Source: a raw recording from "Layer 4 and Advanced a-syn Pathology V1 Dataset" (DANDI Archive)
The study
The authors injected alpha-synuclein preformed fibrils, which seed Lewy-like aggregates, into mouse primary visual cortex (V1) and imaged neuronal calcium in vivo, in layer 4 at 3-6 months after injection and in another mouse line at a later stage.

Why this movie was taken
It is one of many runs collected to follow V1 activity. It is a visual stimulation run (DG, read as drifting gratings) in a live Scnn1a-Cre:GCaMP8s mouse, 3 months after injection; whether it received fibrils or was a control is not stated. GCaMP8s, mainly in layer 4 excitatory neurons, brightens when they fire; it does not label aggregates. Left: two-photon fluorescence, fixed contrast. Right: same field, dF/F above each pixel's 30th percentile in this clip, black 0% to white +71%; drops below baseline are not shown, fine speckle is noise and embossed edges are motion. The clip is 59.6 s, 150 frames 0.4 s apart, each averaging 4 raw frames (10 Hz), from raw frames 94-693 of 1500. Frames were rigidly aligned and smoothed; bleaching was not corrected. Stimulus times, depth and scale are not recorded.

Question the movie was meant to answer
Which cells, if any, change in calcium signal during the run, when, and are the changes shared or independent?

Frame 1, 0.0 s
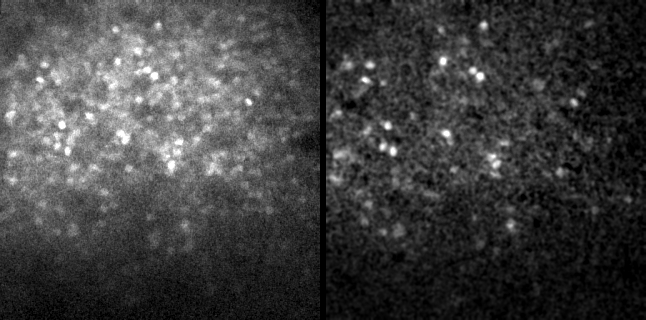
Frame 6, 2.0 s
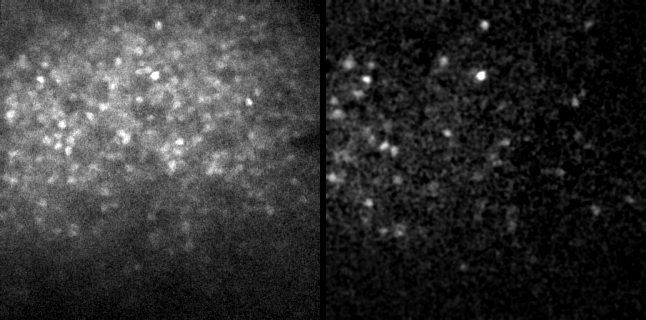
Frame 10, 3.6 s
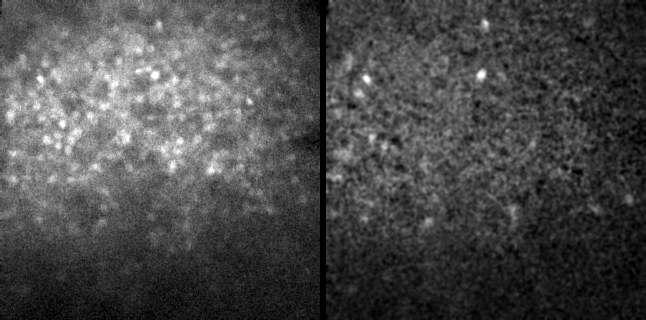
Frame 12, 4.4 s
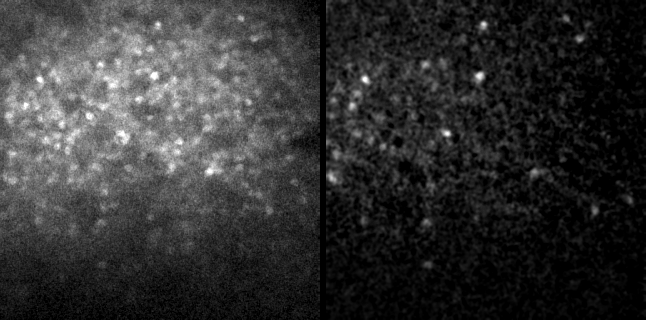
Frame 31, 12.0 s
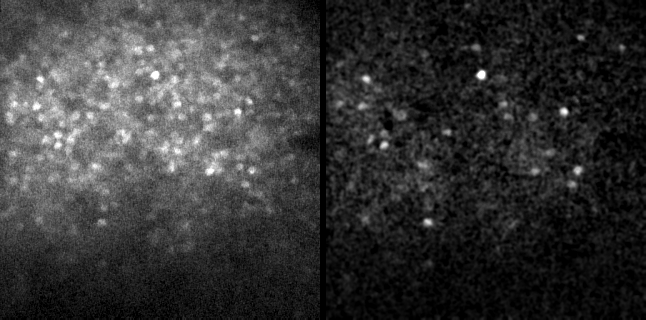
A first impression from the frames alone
Touching neurons swap roles about 45 s apart. Seen: both are bright at 0.0 s. One then dominates, strong in most sampled frames to 15.2 s, while its partner is dim. At 45.6, 49.2 and 50.8 s the bright soma sits at the partner's place and the formerly dominant cell is not evident. Other neurons keep their positions at 50.8 s, so a sideways slip of the dominant cell is unlikely. The notes treated the late cell as part of a mostly new set. Inference: adjacent layer 4 cells may have different tuning, or be active in different network states, despite neighbouring positions.

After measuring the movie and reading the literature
Two neighbouring visual neurons active at different times
Two side-by-side neurons in mouse visual cortex start out active together, then one stays active on and off for about 38 s and falls silent, and some seconds later the other lights up alone, which is no more than independently active neighbours would do.

What could not be done comes first. Direction tuning is untestable because stimulus times are absent, and the pair could not be found in either other movie of this mouse. The claim therefore rests on one pair and one switch.

The two neurons are real. Both somata are visible when quiet, their centres are 10.5 px apart while residual motion is at most 0.5 px, and NMF returns both centres whichever number of components is used. Both are active for 2 s. The lower-right cell, B, stays strongly active to about 16 s and fires in weakening bouts until about 39 s, later than the reader stated. Neither is active for about 5 s. The upper-left cell, A, then fires alone from 44.8 to 52 s.

Is this a relation between the two? Nothing requires one. Their correlation is no more negative than for time-shifted traces (p=0.36). Mutually exclusive epochs are common among adjacent pairs (35 of 53 here) but exceed a circular-shift null in none of six movies; adjacent cells are slightly positively correlated in four. The pair is extreme (top 0.8% of all pairs), but was chosen for being striking.

Between B's decline and A's bout the field goes quiet near 41 s. Of 118 active cells, 71 are on only before, 9 only after and 38 in both; A belongs to the last class, B to the first. This is mainly a shutdown, not a replacement of one set by another. Eleven cells share A's profile and 22 share B's. B was already weakening, so the event is not its whole explanation.

Could the processing have made it? Averaging four raw frames hides anything faster than 0.4 s but cannot move a source. Projection is not involved, although a single optical plane leaves true 3D contact unknown. Display clipping makes peaks lower bounds. The clip is 600 of 1500 raw frames, so the apparent swap may depend on the excerpt. A focus change at 41 s is the main artefact: inactive somata dim to a median 0.90 and their pattern changes slightly. But B's late contrast, 0.58, is lower than in all 97 inactive somata, and A rises and decays as a transient. A small focus contribution remains possible.

The reader's inference, different tuning or network states, is compatible but its cause is untested, and no fibril link can be drawn. Nearby mouse V1 cells with different responses are established, layer 4 included (PMC5078743; PMC4974656). The result is genuine and ordinary.

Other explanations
1. One sliding source or rigid motion: about 0.01. Residual shift at most 0.5 px against 10.5 px; both bright at once at 0 s; NMF separates them.

2. Focus step near 41 s as the main cause: about 0.04; a small contribution is not excluded. For: background and sharpness fall at 41 s; inactive-soma pattern correlation is 0.93-0.96 across the step against 0.97-0.98 within; median inactive-soma contrast falls to 0.90 at 41-42.4 s and is 0.96 at 53-60 s; B's raw trough falls to 0.85 of its earlier trough (cell median 0.94). Against: B's late contrast, 0.58 of its earlier trough value, is lower than all of 97 inactive somata (0 of 97 as low, 0 of 18 nearby; 5% as low at 41-42.4 s), so it exceeds any shared focus loss; A holds 0.88 at the step and then rises and decays as a transient. No focus step of known size was available as a positive control.

3. Bleaching of B: about 0.02. Other cells, and A, reach full amplitude late.

4. Mutual inhibition: about 0.03. Co-active start, silent gap, r within null, near-pair exclusivity not above null in 0 of 6 movies.

5. Fibril effect: cannot tell; injection status is not recorded.

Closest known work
Nearest: PMC5078743 (opened): orientation preferences mixed salt-and-pepper in mouse V1, layers 2/3, 4 and 5 imaged, with only weak clustering within minicolumns. Same: layer 4, neighbour scale, nearby cells may respond differently. Differs: OGB-1, known stimuli, many volumes.

PMC4974656 (opened): diverse tuning with weak clustering, length constant 38 um, in V1 pyramidal cells. Same principle; differs in measured tuning and no single-pair time course in the passages read.

PMC8643497 (opened): striatal PFF mice, S1; pairwise correlations raised during whisking, unchanged when stationary. Same fibril approach; no adjacent-pair result in the passages read.

PMC6971207 (opened): Scnn1a-Cre layer 4 V1 calcium imaging. Same cell class; different question.

PMC7092962 (abstract opening only): responsiveness rises from layer 2 to layer 4.

Left as new: only this particular pair's time course; nothing in principle.

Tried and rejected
Sliding source, rigid motion and bleaching rejected. Focus step tested on 97-135 inactive somata: too small to explain B's fall. Neighbour exclusivity above chance: not found in 0 of 6 movies; it is below the null in 4 (other6, other2, other3, other5). My first wording, a field-wide turnover of active sets, was narrowed to mostly a shutdown. Field matching to the other mouse-1273 movies, with flips and limited rotations at unit scale, failed. NMF was run in place of full CNMF.

